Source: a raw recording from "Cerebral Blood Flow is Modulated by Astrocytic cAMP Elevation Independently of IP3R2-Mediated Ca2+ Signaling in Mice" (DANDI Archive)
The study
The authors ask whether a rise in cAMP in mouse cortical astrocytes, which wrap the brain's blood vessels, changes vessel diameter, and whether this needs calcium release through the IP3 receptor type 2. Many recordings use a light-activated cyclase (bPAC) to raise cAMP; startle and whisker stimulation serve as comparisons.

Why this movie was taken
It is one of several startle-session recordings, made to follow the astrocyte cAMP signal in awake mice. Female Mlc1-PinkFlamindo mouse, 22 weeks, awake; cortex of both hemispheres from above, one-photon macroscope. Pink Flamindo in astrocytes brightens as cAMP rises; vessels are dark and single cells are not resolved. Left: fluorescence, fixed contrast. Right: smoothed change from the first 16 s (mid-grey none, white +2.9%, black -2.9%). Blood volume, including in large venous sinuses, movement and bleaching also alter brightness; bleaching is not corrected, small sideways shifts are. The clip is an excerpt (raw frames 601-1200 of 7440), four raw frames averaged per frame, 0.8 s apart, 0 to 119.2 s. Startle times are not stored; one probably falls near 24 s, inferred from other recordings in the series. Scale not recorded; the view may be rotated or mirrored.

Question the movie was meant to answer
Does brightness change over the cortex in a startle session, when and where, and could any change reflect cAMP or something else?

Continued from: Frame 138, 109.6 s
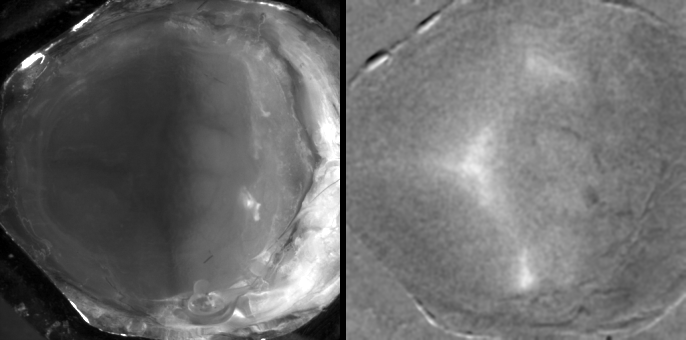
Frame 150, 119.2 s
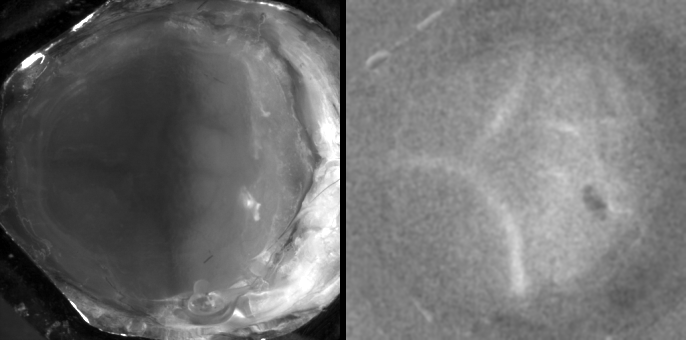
The mouse's cerebral vessels are probably repeating their post-movement response: brief filling, then less blood or better-oxygenated blood. Tissue beyond the fork is darkest at 110.4 s, about 0.3% below reference, and a curved dark vessel is still faintly visible at 111.2 s. By 112.0 s the presumed sinus Y has sharpened and bright branches appear, one at nearly the same place as the dark vessel, the same reversal seen between 28.8 and 33.6 s. Short bright branches also flank the stem, as tributaries draining both hemispheres might. The rim edges stay weak and steady, so displacement cannot readily explain this.

The sinuses peak near 114.4 s, then fade, while the thin branches last longer and the tissue band brightens over several seconds to about 1.1% at 119.2 s, about 10 s after the surge. A delayed astrocyte cAMP rise is plausible, but this third repeat fits slow small-vessel draining equally well, and the clip ends before the band's decay can be seen. Cortex on both sides of the stem rises with the vessels to about 0.3%, then settles near 0.2%. Slow dimming from bleaching or drift, which has lowered the rim outside the brain by nearly half a percent, could hide part of a small cortical rise.

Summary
Astrocyte endfeet ensheathe brain vessels, so arousal signals such as noradrenaline could raise astrocyte cAMP while blood flow also changes. In this movie, the clearest responses are vascular or mechanical. The presumed venous confluence, where the sagittal sinus meets the transverse sinuses, brightened briefly at 8 s. It surged at 23.2 to 24.0 s, to over 7% above reference, and at 108.0 to 108.8 s, to over 4%, reversing within seconds, with a milder episode at 73.6 to 78.4 s. A bracing or startled mouse probably emptied these veins, as locomotion does in other work (PMC11931294), with tilt or defocus contributing.

Broad darkening followed at 10 to 11, 27 to 30, 80 to 82 and 109.6 to 111.2 s, probably refilling or dilation. After the last three, the sinus Y and thin branches then brightened (32 to 38, 82 to 88 and 112 to 116 s), suggesting less blood or better-oxygenated blood. Tissue beyond the fork brightened more slowly, holding near 1.5 to 2% from 42 to 63 s and again at 86 to 92 s. Both hemispheres followed it at about a quarter to a third of that size. At 119.2 s a modest brightening and a weaker Y remain.

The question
Partly. Brightness clearly changes in time and place, but the movie cannot establish an astrocyte cAMP rise. The surges at 24.0 and 108.8 s, and their reversals at 25.6 and 109.6 s, are too fast and sinus-shaped for cAMP. The Y at 42.4, 85.6 and 119.2 s also points to blood. The best cAMP candidate is the slower brightening at 49.6 to 57.6 s, some 25 to 34 s after the probable startle: about 1.9% beyond the fork and 0.5 to 0.6% in the cortex of both hemispheres. It is too large for the measured displacement, and astrocyte cAMP peaks on this timescale during sustained noradrenaline release. However, startling air puffs gave no detectable astrocyte cAMP rise in one study (PMC6981284), the band and cortex also stepped with movement within 0.8 s, the rim outside the brain rose slightly too, and slow small-vessel draining could mimic the rest. Four other startle recordings of the series show the sinus brightening and a slower brightening beyond the fork after a jolt at about 23 s, so the sequence is reproducible, but repetition does not separate cAMP from blood. Unstored startle times prevent firm attribution.

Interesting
1. One vessel beyond the fork is dark at 28.8 to 29.6 s and bright from 33.6 s, and nearly the same place turns from dark at 109.6 s to bright by 112.0 s. It may fill, then drain or carry better-oxygenated blood. I am fairly sure of the reversal, unsure of its cause. Multiwavelength reflectance imaging plus an intravascular dye would separate volume from oxygenation.

2. The confluence empties abruptly and recovers within seconds, perhaps because dural veins constrict or because bracing changes intracranial or venous pressure. Confidence is moderate, since tilt or defocus could contribute. Synchronised body video, muscle recordings, intracranial pressure and focus tracking would test this.

3. Slow brightening is strongest in tissue beyond the fork, possibly midbrain or cerebellum, while the cortex follows nearly the same time course more weakly. Astrocytes there may respond more strongly to noradrenaline, but I have low confidence: vascular changes, scattered light, optics or expression could explain it. Anatomical registration, a cAMP-insensitive indicator, haemoglobin correction and beta-receptor blockade with timed startles would discriminate.

